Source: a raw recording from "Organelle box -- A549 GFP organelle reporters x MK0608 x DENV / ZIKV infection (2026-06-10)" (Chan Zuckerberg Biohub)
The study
Live A549 human lung adenocarcinoma cells carry one GFP organelle marker and one mCherry virus reporter. Wells combine MK-0608, an inhibitor of viral genome replication, or its solvent DMSO with no infection or with dengue or Zika virus.

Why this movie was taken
It is one of 9 fields of well 04, uninfected with 30 µM MK-0608, a drug-without-virus control for the uninfected DMSO wells and the Zika-infected wells with either treatment. Top left: GFP-TOMM20 (mitochondrial outer membrane), maximum projection that may not span the whole cell depth. Top right: label-free phase, one plane. Bottom left: mCherry pAL17, a Zika translocation sensor; from general knowledge, such sensors are anchored in the endoplasmic reticulum and move into the nucleus when cut by viral protease. Bottom right: merge, GFP green, mCherry magenta. Spinning-disk confocal, 0.352 µm per pixel. Only 4 frames, at 0, 6, 12 and 18 h after the first, so cells can move, divide or detach unseen. Fixed contrast, gamma 0.7, bright parts may saturate; no correction for bleaching, drift or focus. Fields of one well may overlap and are not independent replicates. The field was not chosen for what it shows.

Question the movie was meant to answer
In uninfected cells given MK-0608, do the mitochondria, the sensor's distribution, or cell number and shape change over 18 h, and if so how?

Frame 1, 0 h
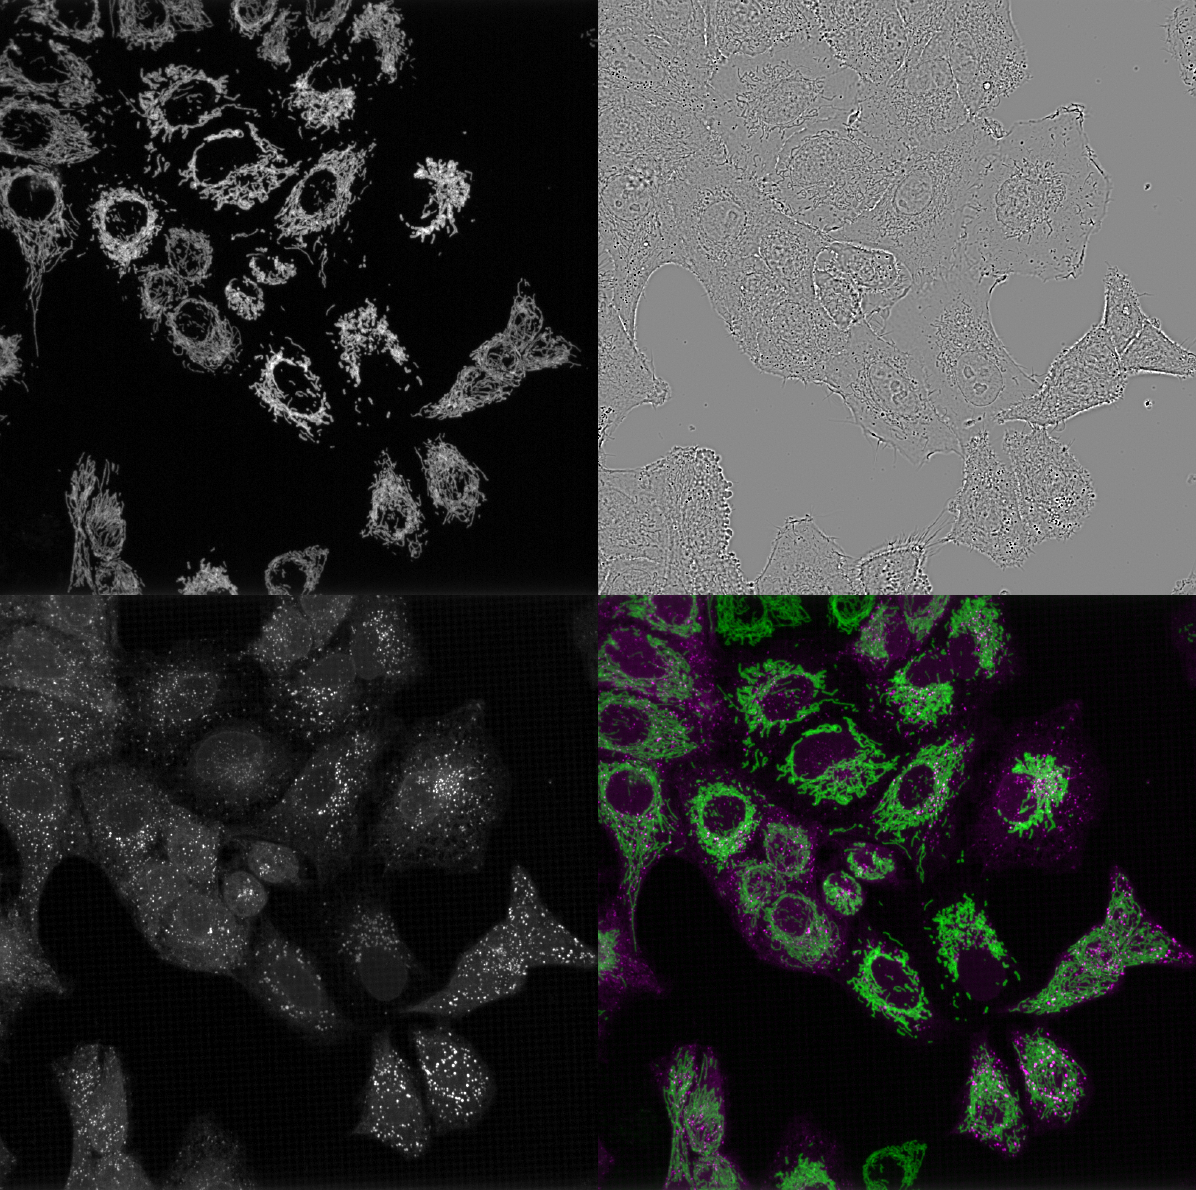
These A549 cells are epithelial-type lung cancer cells that crawl, divide and stick together in islands. Their mitochondria continually fuse, divide and move along microtubules, and GFP-TOMM20 marks the outer membrane. MK-0608 is a nucleoside analogue aimed at the viral RNA polymerase. With no virus present, the test is whether the drug itself disturbs the host cell; some related 2'-C-methyl nucleosides inhibit mitochondrial RNA polymerase, so mitochondria are a sensible place to look.

The cells look attached and mostly well spread, with broad, thin margins facing open substrate. Mitochondria form perinuclear networks, but cells differ: compact or elongated cells hold fine, long filaments, while several broad, flat cells carry thicker, brighter, shorter pieces, some clustered on one side of the nucleus. Two small neighbours within the island, sharply outlined in phase, hold compact mitochondria and may be recent daughters, though division was not seen.

The pAL17 sensor is diffuse with many bright puncta, possibly lysosomes, where mCherry resists degradation. Some nuclei already match or exceed their cytoplasm, so without virus nuclear signal alone cannot mean protease cleavage. The time since drug addition is not given, so this variation is a starting point, not a drug effect.

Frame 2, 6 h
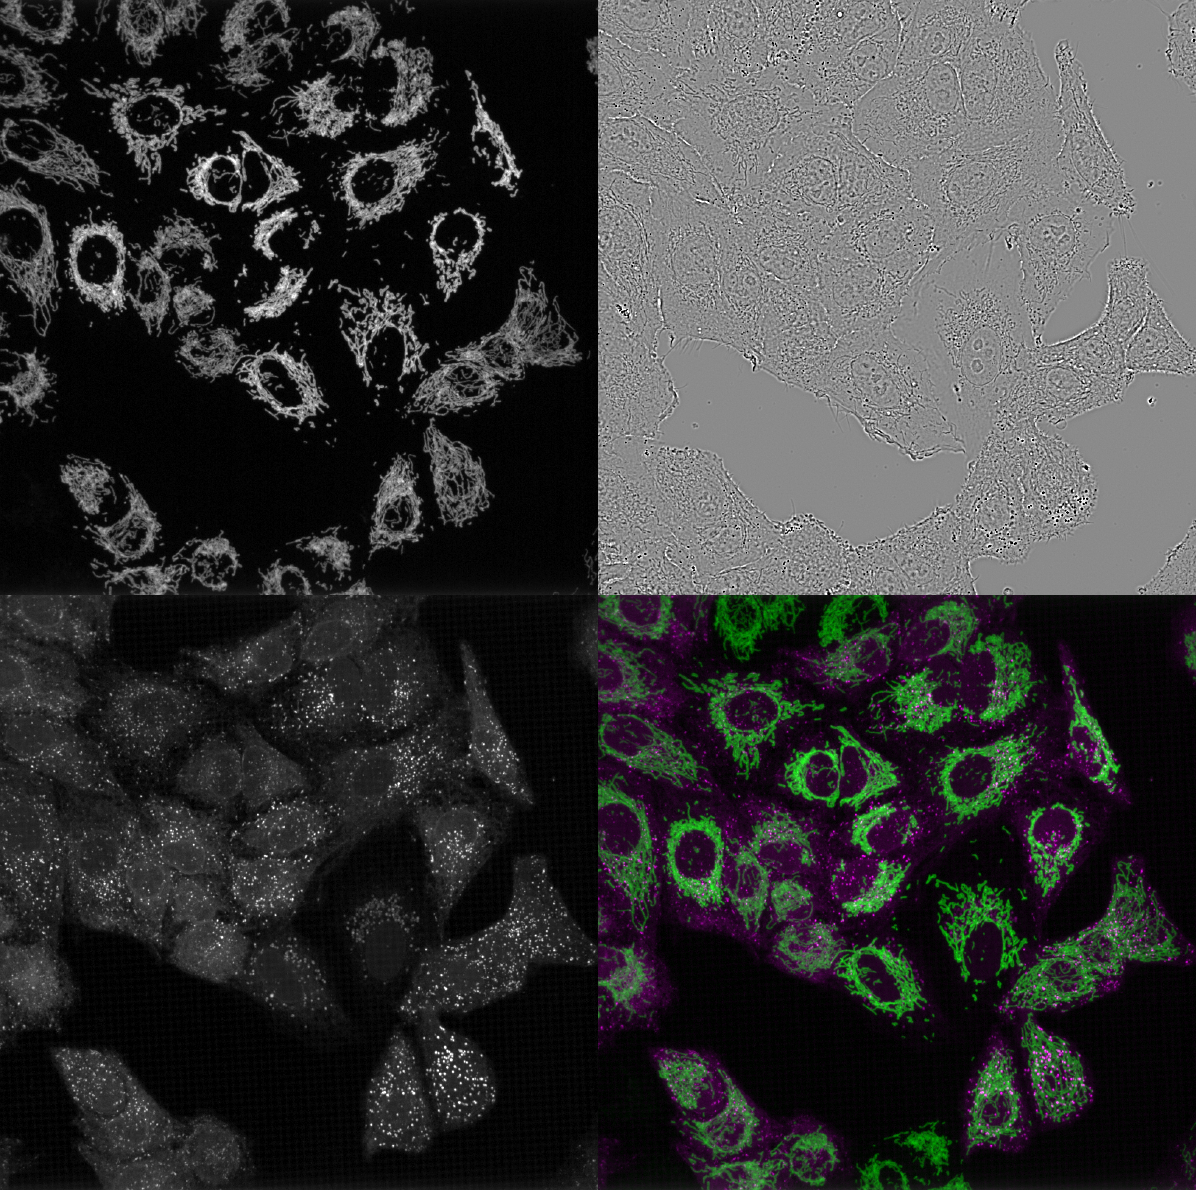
The cells are still growing and moving under the drug. The broad, flat cell at the island's edge, whose mitochondria were gathered beside its nucleus, has probably divided: two narrower cells with similarly bright mitochondria now occupy its place. A large cell inside the island likewise seems to have given way to a closely apposed pair. Both mitoses would have fallen between frames, so migration could also explain these changes. The two small, sharply outlined neighbours have spread and flattened, which strengthens the earlier guess that they were new daughters. Cells around the open substrate have advanced and met, narrowing the gap.

Mitochondria are not breaking up across the field. Two of the broad cells with short pieces now hold longer, more connected tubules, as ongoing fusion would produce, although TOMM20 shows shape, not respiration. The pAL17 sensor remains diffuse and punctate, with no general shift into nuclei. I see no clear rounding or death, but without the DMSO wells a modest slowing of growth cannot be excluded.

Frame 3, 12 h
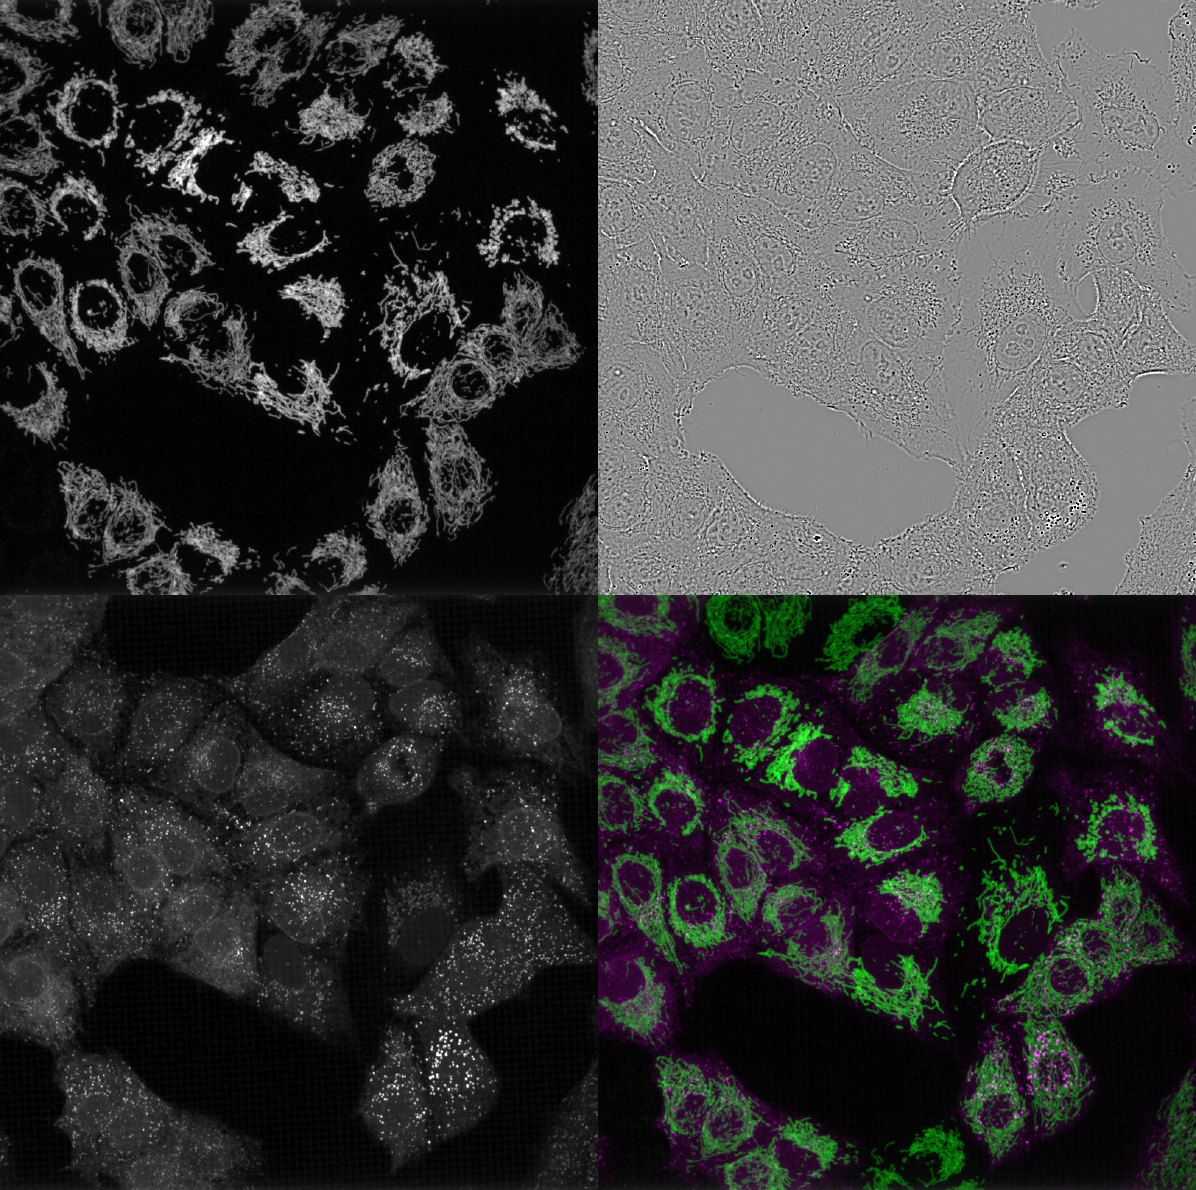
The cells keep migrating under the drug, and one is very probably in mitosis. The large cell beside the upper-right open substrate has drawn in to a compact, sharply outlined body with fine retraction fibres, and its mitochondria form a ring of short pieces. At its centre the interphase nucleus, about 16 µm wide at 6 h, has given way to a narrow zone of about 6 by 11 µm, darker than the cytoplasm in both TOMM20 and pAL17; phase shows no nuclear outline. Condensed chromosomes after nuclear envelope breakdown would exclude both markers this way, though DNA is not labelled. Mitochondria normally fragment from G2 into mitosis [PMC3542011], so its short pieces need no drug effect.

Near the upper edge, one broad cell has probably already divided: two small cells with small nuclei occupy its place. The spindle-shaped cell has broadened into open space, whereas the central gap has narrowed only slightly.

Elsewhere mitochondria diverge cell by cell. The broad cell at the island's right edge now holds mostly short, thick, rounded pieces, and the bright closely apposed pair has moved apart, with denser, clumped networks. A neighbouring broad cell keeps the longer tubules it gained by 6 h, and fine filaments persist in elongated cells. A drug effect limited to some broad cells cannot be excluded.

The pAL17 sensor shows no general nuclear shift. Its largest puncta remain in a vesicle-rich cell, fitting but not proving lysosomes.

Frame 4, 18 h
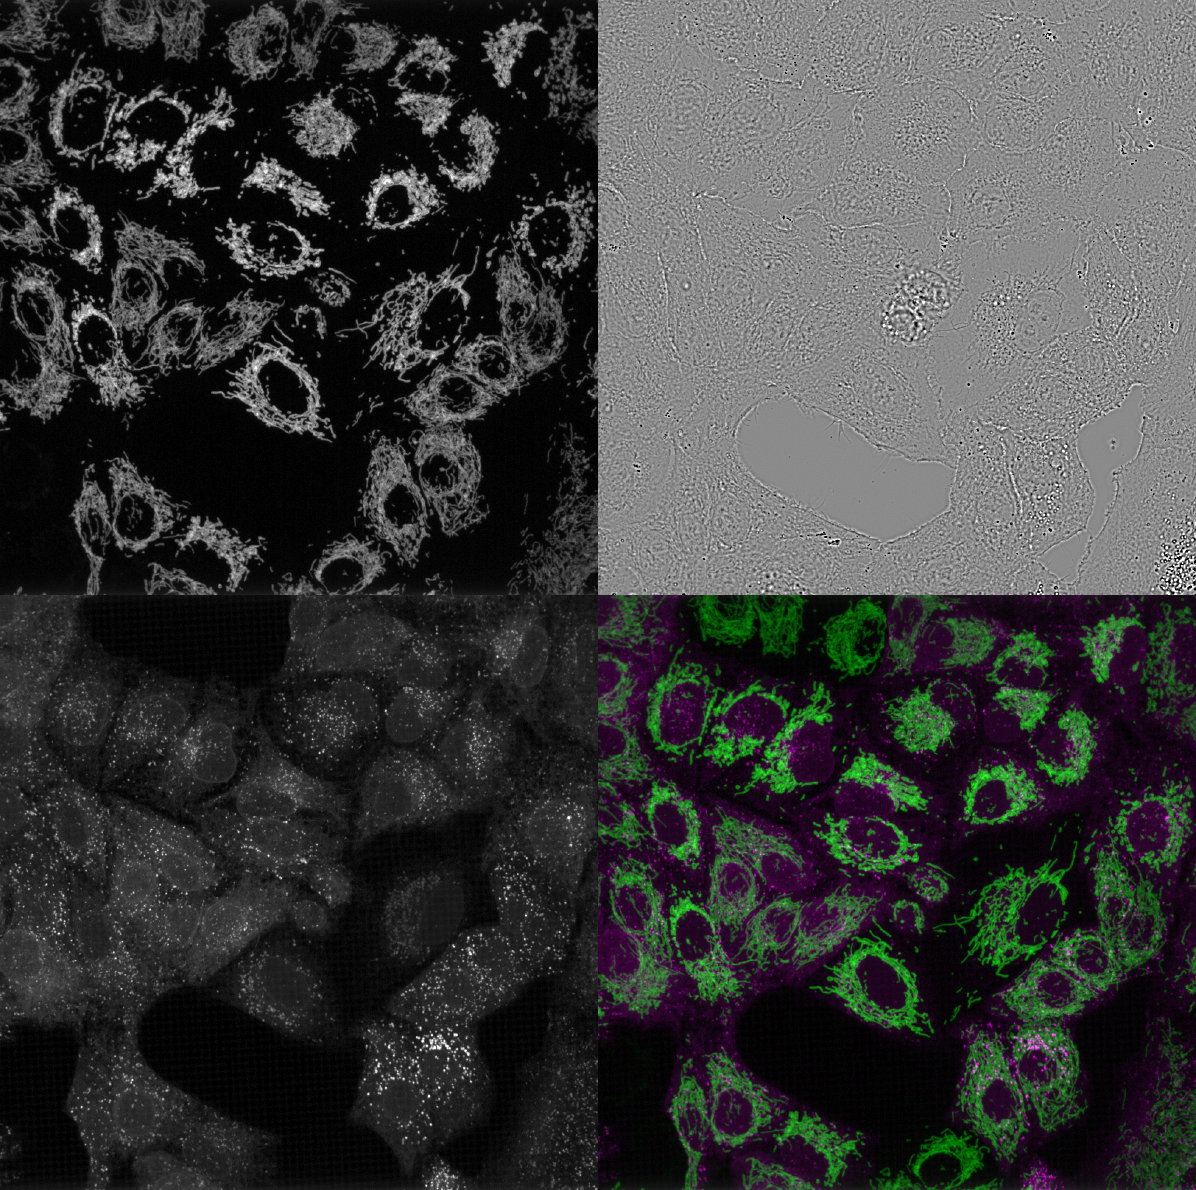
The cells are still dividing and closing gaps after 18 h with the drug. The compact cell that looked mitotic has probably finished: two flatter cells with re-formed nuclei and bright mitochondria now lie where it was, although cytokinesis was not seen. Cells have advanced into the central gap, mainly from its left end, cutting it from about 2900 to 1900 µm², and the upper-right gap has closed, partly by cells arriving from outside.

Inside the island, a broad cell with clumped mitochondria has given way to two small, rounded, bubbly bodies. Together they show only about a third of its TOMM20 signal, although the projection can miss part of a rounded cell. They could be blebbing new daughters or the remains of an apoptotic cell; both still hold the sensor. The cell they replaced was probably itself one of the 0 h pair, which would make another division rather early for A549 and slightly favours death. One such event says nothing about toxicity.

The broad cell beside them still holds long tubules, whereas the right-hand one still holds short pieces, so the fusion and fission balance seems to differ from cell to cell. The pAL17 sensor shows no general nuclear move; in the vesicle-rich cell its puncta have gathered beside the nucleus, as lysosomes can. No strong field-wide effect appears, but subtle ones need comparison across several DMSO fields.

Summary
These A549 cells kept crawling, spreading and dividing for 18 h in MK-0608 without virus. At 0 h, cells with fine, filamentous TOMM20-marked mitochondria sat beside broad cells with brighter, thicker and shorter ones. By 6 h, two larger cells had probably each become a pair, and two small neighbours had flattened, as new daughters do. At 12 h one compact cell was very probably in mitosis: its nucleus had given way to a narrow central zone excluding both markers, ringed by short mitochondria, and by 18 h two flat cells lay there. Another broad cell near the upper edge had probably divided by 12 h. Cell-free substrate fell from about 31% of the field to 21, 13 and 5%.

Mitochondrial shape changed cell by cell: tubules lengthened in two broad cells by 6 h, another held short pieces at 12 and 18 h, and both forms remained at the end. This fits a locally varying balance of fusion and fission. The pAL17 sensor stayed diffuse and punctate. One bubbly pair appeared at 18 h, either blebbing daughters or apoptotic remains.

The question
Largely answered for gross change. The share of mitochondrial length in short pieces stayed at about 6% throughout. It was also nearly flat in two other fields of this well (4 to 5%, 6 to 7%) and in two DMSO fields (7 to 9%), but rose from 6 to 11% in an untreated Zika-infected field, so the measure can detect fragmentation. The offset between drug and DMSO fields was present at 0 h and may reflect cell density. The sensor showed no general nuclear shift, whereas many nuclei filled with it in the Zika field; its puncta gathered beside the nucleus in one vesicle-rich cell. Cells became more numerous and crowded, through probable division and entry from outside, and most stayed flat. Open space closed in the DMSO field that had any, too. Strong toxicity is therefore unlikely here. Modestly slower growth or impaired respiration cannot be excluded: so few fields, with unequal starting density, give no growth rate; TOMM20 does not report respiration; and the time of drug addition is unknown.

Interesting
1. Some cells have clear TOMM20 but almost no pAL17, notably a group at the island's upper edge in every frame. They may have lost or silenced the sensor. Similar cells occur in a DMSO field, so the drug is not needed. I am fairly sure it is low there, but not why. Sorting these cells and measuring transgene copies and transcripts would test this; in infected wells they could pass for sensor non-responders.

2. Probable daughters share a mitochondrial style: both cells of the pair at 6 h have bright networks. Sisters may inherit mitochondrial state or TOMM20 level, or this may reflect local conditions. Confidence is low to moderate. Imaging every 10 minutes with lineage tracking would compare sisters with unrelated neighbours.

3. The vesicle-rich cell keeps unusually large pAL17 puncta for 18 h, gathered near the nucleus at the end. mCherry stays fluorescent in lysosomes [PMC3931630], so this could be lysosomal build-up, stress or ageing. Cells with large puncta also occur with DMSO. The persistence is clear; the lysosomal identity is a guess. LysoTracker or LAMP1 staining, with and without MK-0608, would test it.

